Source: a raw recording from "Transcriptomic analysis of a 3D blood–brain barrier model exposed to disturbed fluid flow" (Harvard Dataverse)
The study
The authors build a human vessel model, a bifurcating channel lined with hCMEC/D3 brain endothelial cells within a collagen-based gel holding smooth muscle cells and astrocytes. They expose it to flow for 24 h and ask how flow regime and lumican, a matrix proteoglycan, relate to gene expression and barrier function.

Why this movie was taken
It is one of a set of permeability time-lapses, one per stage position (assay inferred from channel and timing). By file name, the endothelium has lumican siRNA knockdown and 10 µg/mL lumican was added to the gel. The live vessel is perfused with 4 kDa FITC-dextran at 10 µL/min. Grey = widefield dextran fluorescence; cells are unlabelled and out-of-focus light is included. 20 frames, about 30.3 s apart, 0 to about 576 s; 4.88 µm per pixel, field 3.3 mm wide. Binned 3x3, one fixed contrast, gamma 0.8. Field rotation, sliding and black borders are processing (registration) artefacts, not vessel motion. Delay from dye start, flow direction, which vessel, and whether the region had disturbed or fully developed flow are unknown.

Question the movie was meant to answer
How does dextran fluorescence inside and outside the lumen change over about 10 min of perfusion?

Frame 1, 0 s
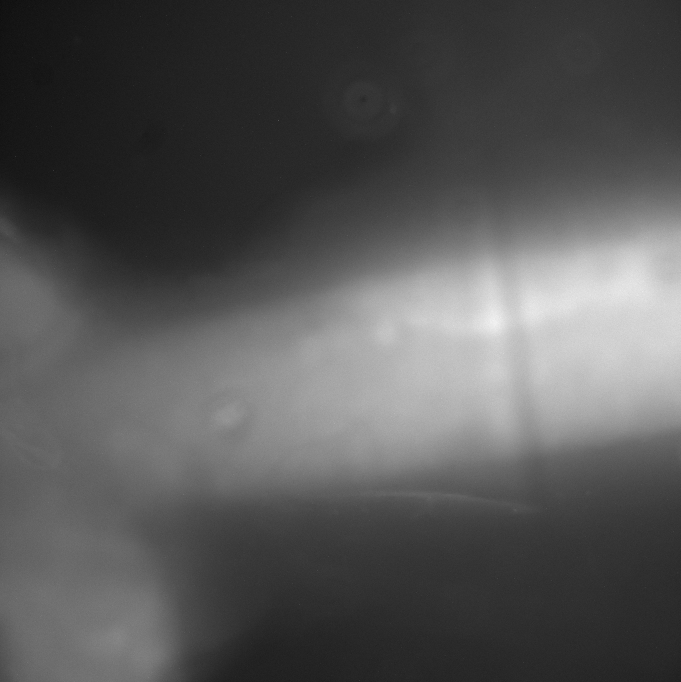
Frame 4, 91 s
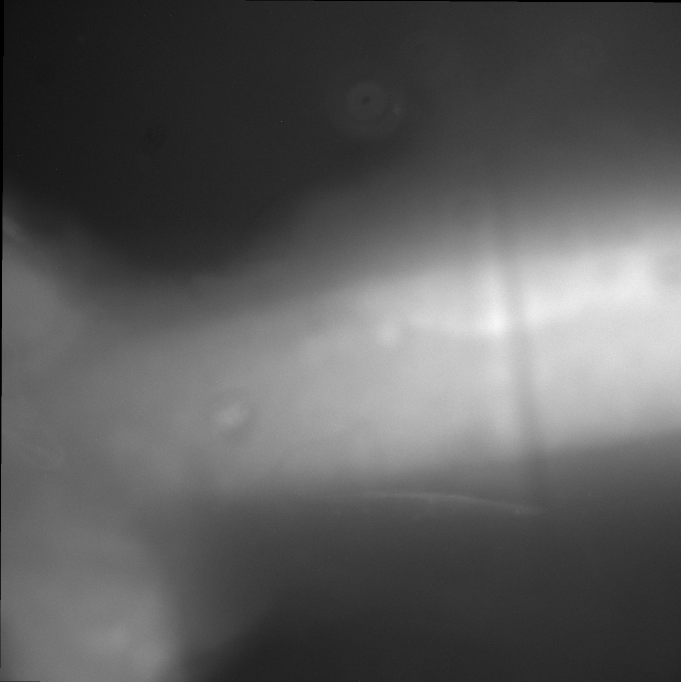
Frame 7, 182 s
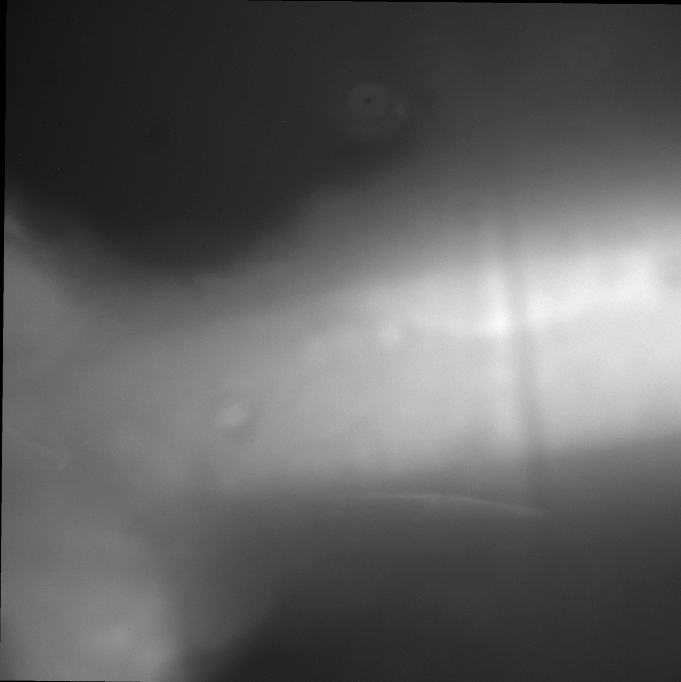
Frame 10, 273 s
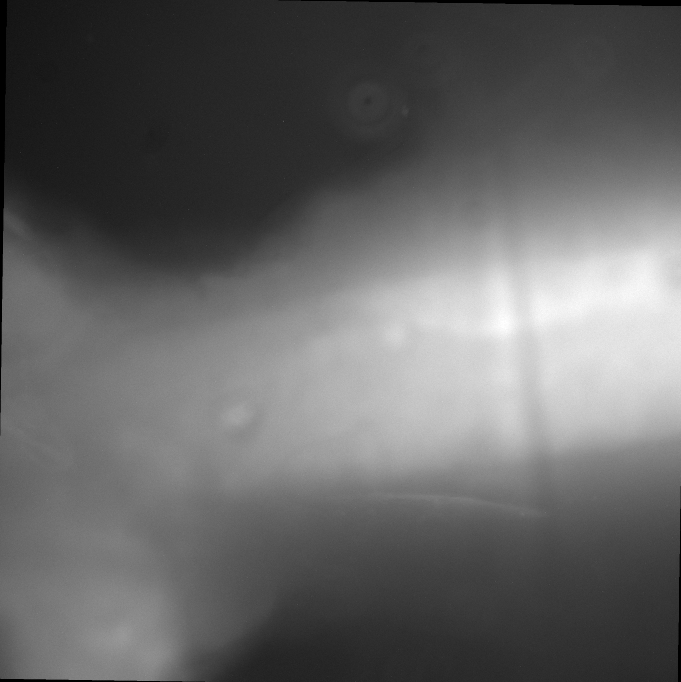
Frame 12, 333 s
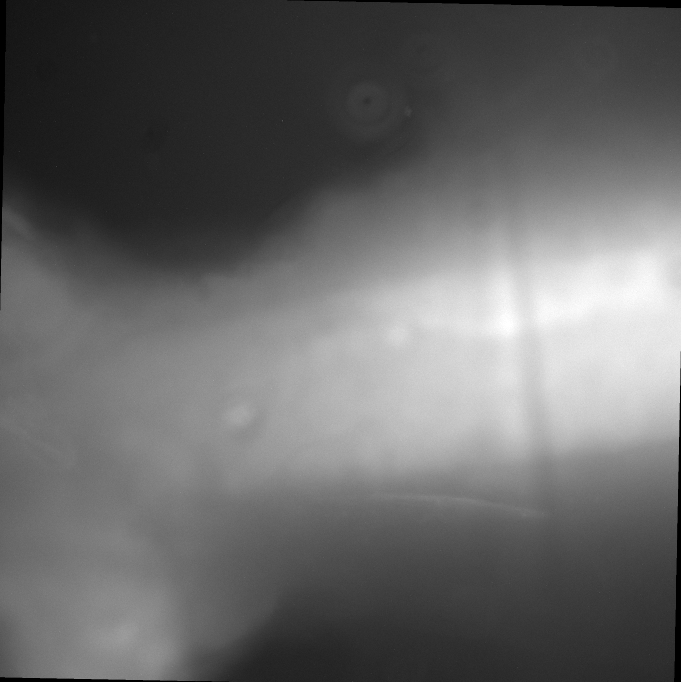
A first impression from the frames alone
A fixed, scalloped edge limits where tracer gathers and does not follow the vessel wall. Seen: the gel inside the edge brightens while the dark side gains little, so the edge is faint at first and grows crisp without advancing. It lies close to the wall near the junction, then turns away steeply, until by eye it is well over half a millimetre from the lumen. A small tag projects from its lower part and a tiny bright speck sits on its upper part, both staying with it. Established: a freely diffusing 4 kDa tracer leaking from a wall should give a smooth, advancing profile roughly parallel to that wall. Inference: dye meets a structural limit such as the gel edge, a dye-excluding support, compacted matrix or the end of a fluid-filled gap. If so, permeability calculated as if the gel were uniform would depend on where the measuring region sits relative to the edge.

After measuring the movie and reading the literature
Leaked dye builds up to a fixed edge
In one engineered blood vessel, dye leaking into the surrounding gel builds up mainly as far as an almost fixed, irregular edge that does not follow the vessel wall; the likeliest but untested reason is that the gel ends there, so a leak rate would depend on where it is measured.

What cannot be tested comes first: there is no brightfield, depth stack, collagen image or scrambled-control movie, so the cause of this edge is inferred.

The authors perfuse a gel-embedded brain endothelial vessel with a small dextran and take permeability from how fast a region outside the lumen brightens. In the angle between branches, dye gathers up to an irregular edge. In frames 1-12 the vessel side brightens from 51 to 87 on one normal and the far side from 23.0 to 26.2. The edge stays within 5 px in 11 of 14 columns in frames 4-12 and in 14 of 14 in frames 13-18, but two columns step outward by 8 and 16 px, and an unrestricted search finds five doing so. That detector is also steady in movies without the edge, so I ran a better test: the point where brightness starts to rise moves 5-24 um on three of three normals here and 53-103 um in a straight vessel of another device. A normal below the main vessel also moves just 24 um, so the contrast is not clean, and the devices are not matched.

The edge is about 0.27 mm from the wall near the junction, 0.54 mm farther along, then turns away beyond 1 mm. The tag and speck travel with the vessel. Three facts narrow the claim: a 234 um view jump at frame 13 with a background drop sharpens the edge; the dark side then rises by 34% to frame 18; and the steep arm is gentle early on, when most gain still runs parallel to the vessel.

Similar lobes flank the vessel in position 3, so 2 of 2 junction views show them; three straight views do not. Whether the two junction views are different devices is unknown.

The likeliest account is that dye-accessible gel ends there, against the silicone device or an unfilled pocket. Methods describe a silicone reservoir with needle guides. The scalloped outline argues against a clean moulded wall. Thinner or sloping gel, remodelled matrix and optical shadow remain possible.

With the paper's formula, three sites beyond the edge at 400 um from the wall give 3.5-4.6 and five inside it 6.5-14.4 (1e-6 cm/s, relative use only). Lumen brightness, position along the vessel and glare vary too, and at 500 um the spread overlaps more closely (2.4 beyond, 3.0 inside), so the edge's share is not isolated. The authors' regions are unknown. The passages read do not mention the edge. PMC8698539, which I opened, states that such silicone is impermeable to solute; what remains is one more example, a measurement caution and not new biology.

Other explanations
Boundary between astrocyte gel and smooth-muscle annulus: about 7%. From needle sizes (18-gauge outer diameter about 1.27 mm, established knowledge) the annulus should be about 0.16 mm thick and parallel to the wall; the edge is 0.27 to over 1 mm away and turns off.
Compacted or cell-remodelled matrix: about 8%. Could be irregular, and slowed rather than blocked dye would fit the gentle early steep arm; no collagen image.
Optical cause: about 10%. A PDMS lip or shadow, or gel that is thinner or sloped there, could give a dark lobe in a widefield sum over depth. The view change at frame 13 did sharpen the edge. Against a pure shadow: contrast grows with dye at constant view in frames 1-12, and the edge moves with the scene while the rings slide.
Ordinary advancing front: about 4%. Levels do advance and 2-5 of 14 columns step outward, but the hinge moves far less than in 5_KDlum pos1; the two devices differ in leak rate and history, so that comparison is not a matched control.
Registration artefact: about 1% for the edge itself; it explains slides and borders.

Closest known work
Nearest opened: PMC9700938 (source paper, passages): same device and assay, describes the PDMS reservoir and guides that could create such an edge; the edge is not mentioned in the passages read.
PMC8698539 (opened, passages): states PDMS devices without hydrogel are impermeable to solute transport, the mechanism proposed here; it has vessels directly on PDMS, not an edge within a gel.
PMC11941619 (opened, passages): same form of permeability formula for a collagen microchannel, slope over 5-60 s of initial perfusion, which should limit boundary effects (inference); no edge reported in the passages read.
PMC7785876 (opened, passages): perfused hydrogels in PDMS bioreactors shrink, attributed to cell traction and dissolution; relevant to gaps, no tracer edge in the passages read.
PMC7896003 (search listing only, not opened): dextran penetration into inhomogeneous hydrogels.
Left as new: only a particular example, in these files, of dye build-up limited by an edge.

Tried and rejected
Steepest log-slope as proof of a fixed edge: rejected as sole evidence, since movies without the edge are equally steady by it; replaced by the hinge fit. Maximum curvature: too noisy. Drift as the source: tag and speck move with the bead. Frames 13-20 as dye-gain evidence: set aside because of the jump at 12/13 and the field-wide rise. Normal F crosses the ring and speck and is unreliable. In 5_KDlum the wall finder hit a bright spot in at least one column. Searches for gel detachment or finite-gel effects on vessel permeability found nothing direct.
Processing: registration resampling, 3x3 binning and gamma (undone here) would not create an edge that gains contrast on one side at constant view, but registration and the view jump do alter sharpness and position. Widefield sums over depth, so a sloping gel edge or thinner gel could look like this; not testable.

